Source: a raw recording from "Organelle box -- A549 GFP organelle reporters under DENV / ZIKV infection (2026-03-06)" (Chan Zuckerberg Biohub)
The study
Live A549 human lung adenocarcinoma cells, each well carrying one GFP-tagged organelle marker, were imaged in 3D every 6 h on a spinning-disk confocal: two uninfected wells, one with Dengue virus and one with Zika virus. The collection allows organelles and cell shape to be compared across these conditions.

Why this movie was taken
It is one field of an uninfected control well (A3), one of 17 uninfected fields with this marker; fields of one well may overlap and are not independent replicates. Left: GFP-tagged VPS35, a marker for retromer / endosomes, as a maximum projection that may not span the cells' whole depth, reduced in size, gamma 0.7, with the brightest parts possibly saturated. Right: the same field in label-free phase, reconstructed from brightfield, one plane only. Scale 0.353 µm per pixel. There are only 4 frames, at 0, 6, 12 and 18 h after the first; cells can move, divide or detach unseen between them. Filming began a few hours after virus was added to the infected wells; no virus is reported for this well. Bleaching, drift and focus are not corrected. Predicted nucleus and membrane channels are not shown.

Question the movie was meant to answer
Without virus, how do the VPS35 signal and the cells' number, shape and arrangement compare across the four time points?

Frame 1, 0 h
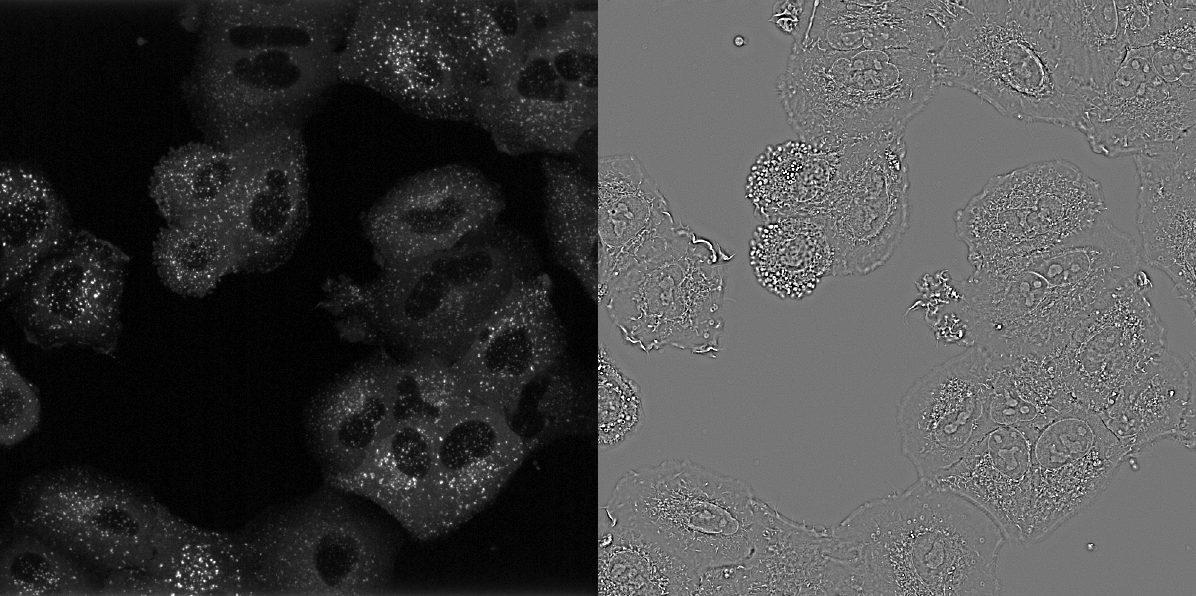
VPS35 is the core subunit of retromer, which in other cells is known to be recruited from the cytosol to endosomes, where it sorts receptors and transporters away from lysosomal breakdown, back to the Golgi or plasma membrane. The GFP tag therefore reports both pools here: a diffuse cytosolic haze that leaves the nuclei dark, and puncta that are probably retromer-bearing endosomes. Dots lying over nuclei most likely sit above or below them, stacked by the projection. Dengue and Zika viruses enter through endosomes, so this uninfected well shows how much retromer and cell layout change without virus.

At 0 h the A549 cells form flat epithelial islands separated by bare substrate, leaving room to spread, migrate or divide. Retromer organization differs between neighbours: some cells gather bright puncta beside the nucleus, where endosomes commonly cluster near the microtubule-organizing centre, while others hold mostly haze and sparse dots. This could reflect expression level, endosome load or cell thickness.

Most cells look well spread, and one at an island's edge has ruffled margins. Two adjacent compact cells have coarsely beaded surfaces but keep puncta and dark nuclei; they may be daughters respreading after division, or stressed cells. A ragged, weakly VPS35-positive tuft beside another island could be a blebbing protrusion or a cell fragment.

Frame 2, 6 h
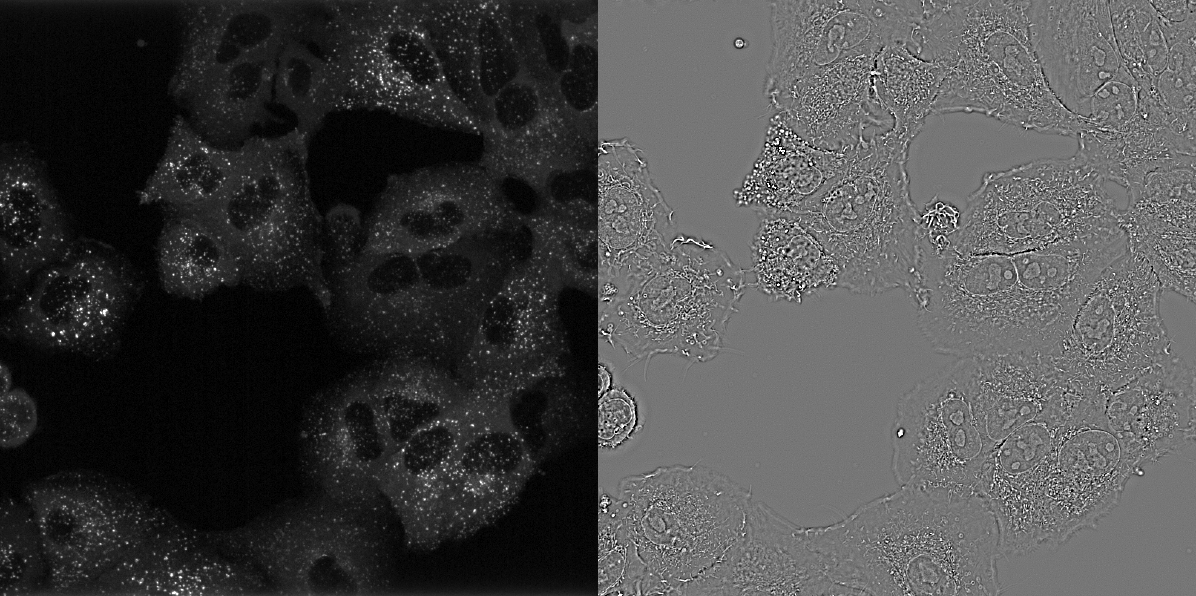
The uninfected cells are spreading and joining into a more continuous epithelial sheet, and bare substrate falls from about 34% to 28% of the field. The group holding the two beaded cells and the cells on the far side of the channel have both met the island between them, so a wide strip of bare substrate has shrunk to an enclosed gap, probably through lamellipodial crawling and new cell-cell contacts.

The two beaded cells have only partly smoothed, and one has extended a pointed margin. They remain attached, which argues against rapid death, but does not prove they are respreading or are sisters. In the upper group, two smaller nuclei now flank a new boundary and small gap where one large nucleus lay, suggesting an unseen division. A third beaded cell, cut by the field edge, has been replaced by two touching rounded cells. It probably divided, since the visible one shows a nuclear outline, though detachment cannot be excluded. The ragged tuft has given way to a compact, shaggy, weakly VPS35-positive body beside the dim cell with two touching nuclei, possibly the same protrusion or fragment.

Retromer keeps its haze and puncta throughout. Several recognisable cells remain punctum-rich or dim, so these differences last at least hours despite the movement.

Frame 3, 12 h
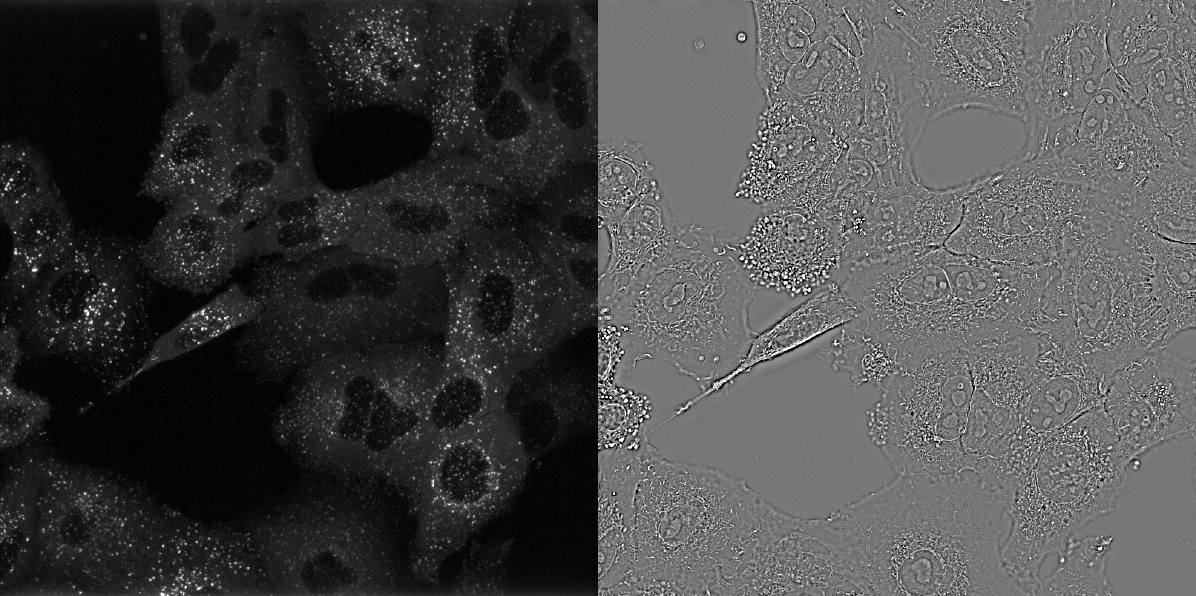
The uninfected epithelium keeps closing and rearranging, with bare substrate down to about 19% of the field. The cells around the enclosed gap have advanced, leaving a smaller opening with a smooth, rounded rim; lamellipodial crawling, perhaps with actin tension along the rim, could do this. The dim, probably binucleate cell has shifted and pushed a thin lamella into bare substrate, and a shaggy tuft again lies at its free margin. A spindle-shaped, punctum-rich cell now spans the open space, drawn into a long tail. It looks migratory or stretched between contacts. Its origin is unseen, but the single-nucleus cell beside the beaded pair has been replaced by two punctum-rich cells, so an unseen division there may have supplied cells, or neighbours moved in.

The two beaded cells remain attached, with dark nuclei and abundant puncta, and are still coarsely beaded; prolonged blebbing, slow respreading or stress is possible. The two rounded cells at the field edge have given way to broader, beaded cells. If they are daughters, beading can accompany respreading after division, which weakens a reading of dying cells.

Retromer still shows haze and puncta. In the lower cluster, one cell's puncta now ring a rounded nucleus with scattered internal texture; endosomes may be redistributing as neighbours shift or as this cell approaches division. There is no field-wide change.

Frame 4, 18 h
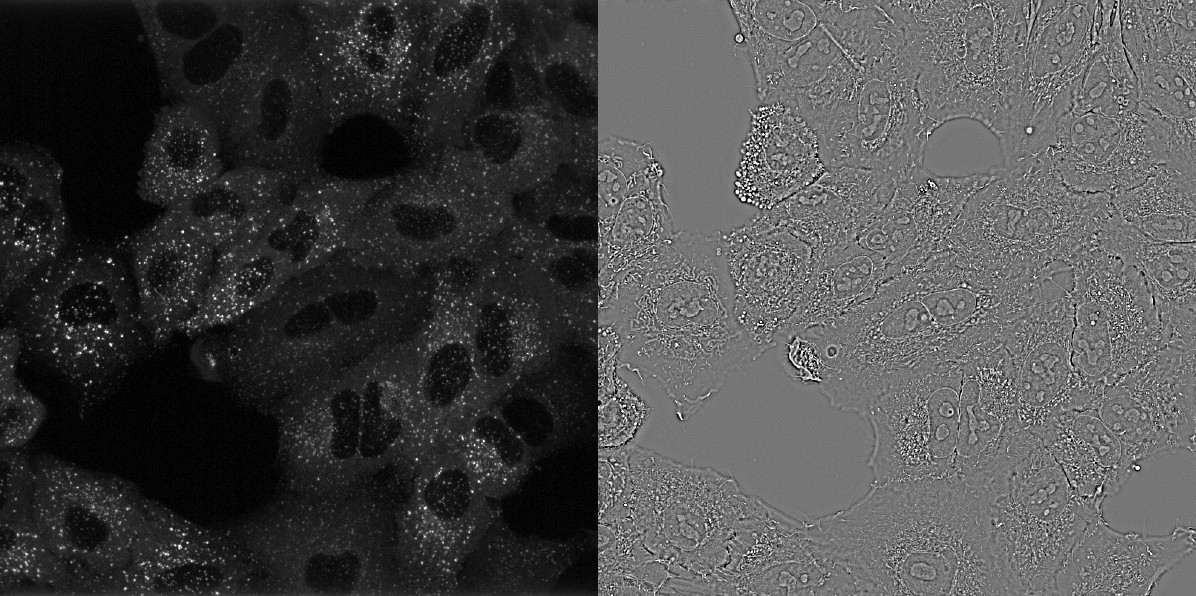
The uninfected epithelium is still consolidating: the enclosed gap has halved in area, from about 650 to 320 µm², and the spindle-shaped cell no longer spans the open substrate. A punctum-rich, elongated cell now lies between the binucleate cell and its neighbours. It is probably the same cell, pulled into the sheet as its tail retracted, though that step was unseen. A dim cell has also spread in below the lower cluster, narrowing another bare area.

The two beaded cells have diverged. The lower one is flatter, has lost most of its beads and meets the cell to its left, which supports slow respreading for that cell. The upper one is smaller and still beaded, suggesting contraction or stress, but its dark nucleus and abundant puncta argue against lysis.

The binucleate cell keeps both nuclei. A compact, shaggy body with a bright VPS35 patch sits at its free margin. Similar tufts lay beside this cell at every earlier time, so it may be a persistent or recurring protrusion, or an attached fragment.

Retromer keeps its haze, puncta and cell-to-cell differences. Where one cell had a perinuclear ring, two punctum-rich cells now lie on either side of a new boundary, each with puncta gathered on one side of its nucleus. The ringed cell probably divided unseen, so its endosomes may have been shared between daughters rather than simply moved within one cell.

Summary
Retromer cycles between cytosol and endosomes in other cells. Here VPS35 shows both a haze and puncta that are probably endosomes, while the epithelial cells carrying it rearrange around open substrate. At 0 h the A549 cells formed separate islands. By 6 h spreading cells had joined islands and enclosed a gap; two smaller nuclei beside a new boundary suggested an unseen division, and two rounded cells replaced a beaded one. By 12 h the gap had become smaller and rounder, a spindle-shaped cell spanned open substrate, and the rounded pair had become broader beaded cells. By 18 h the gap was smaller again, and an elongated cell, probably the spindle-shaped one, lay within the sheet. Of two other beaded cells, the lower finally flattened while the upper became smaller and stayed beaded. Larger spaces remained open.

Haze, puncta and cell-to-cell differences persisted throughout. Puncta changed position locally. One perinuclear ring at 12 h was replaced at 18 h by two punctum-rich cells, probably after a division. Endosome positioning therefore probably varies while overall retromer organization holds.

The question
The movie answers this partly. Without virus, VPS35 kept the same general pattern in all four frames, with no field-wide loss, dispersal or clustering. Counted puncta stayed near 6 per 100 µm² of cell area, and mean signal varied by about 10% without a trend. Smaller changes cannot be interpreted, because bleaching, focus and projection depth are uncorrected.

Arrangement is the clearest result: separate islands at 0 h became a more continuous sheet by 18 h, as bare substrate fell from about 34% to 28%, 19% and 15% of the field. Most cells stayed flat, but beaded, rounded and spindle-shaped cells also occurred. More nuclei appear in the field at 18 h than at 0 h, but division and entry from outside cannot be fully separated. Other uninfected fields, including two from a second well, also filled in and contained beaded or rounded cells. One uninfected field cannot show what virus changes.

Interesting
1. The enclosed gap kept a smooth rim while shrinking from roughly 39 to 25 µm in its longest dimension between 12 and 18 h, halving its area. An actomyosin cable could be pulling it closed alongside crawling; both act in other epithelial gaps (PMC4510701). I am confident in the closure, not the mechanism. Imaging actin and myosin every few minutes, with myosin inhibition or laser cuts to the rim, would test this.

2. Beaded cells had different fates: one flattened, one stayed beaded, and a third was replaced by two rounded cells that became beaded, probably its daughters. Coarse surface beading therefore does not necessarily mean death. It could be prolonged blebbing, stress or slow respreading. I am fairly confident of the different fates, less so about why. Frequent imaging with membrane, caspase and viability reporters would help, and the result matters when beading is scored as viral damage.

3. A probably binucleate cell stayed spread with dim VPS35 and sparse puncta, with a shaggy tuft beside it in every frame. Failed cytokinesis or fusion could explain two nuclei; low tag expression or thinness could explain the dim signal. I am moderately confident it is binucleate, but one cell shows no link. Membrane staining, endogenous VPS35 staining and volume-corrected puncta counts across many cells would test it.

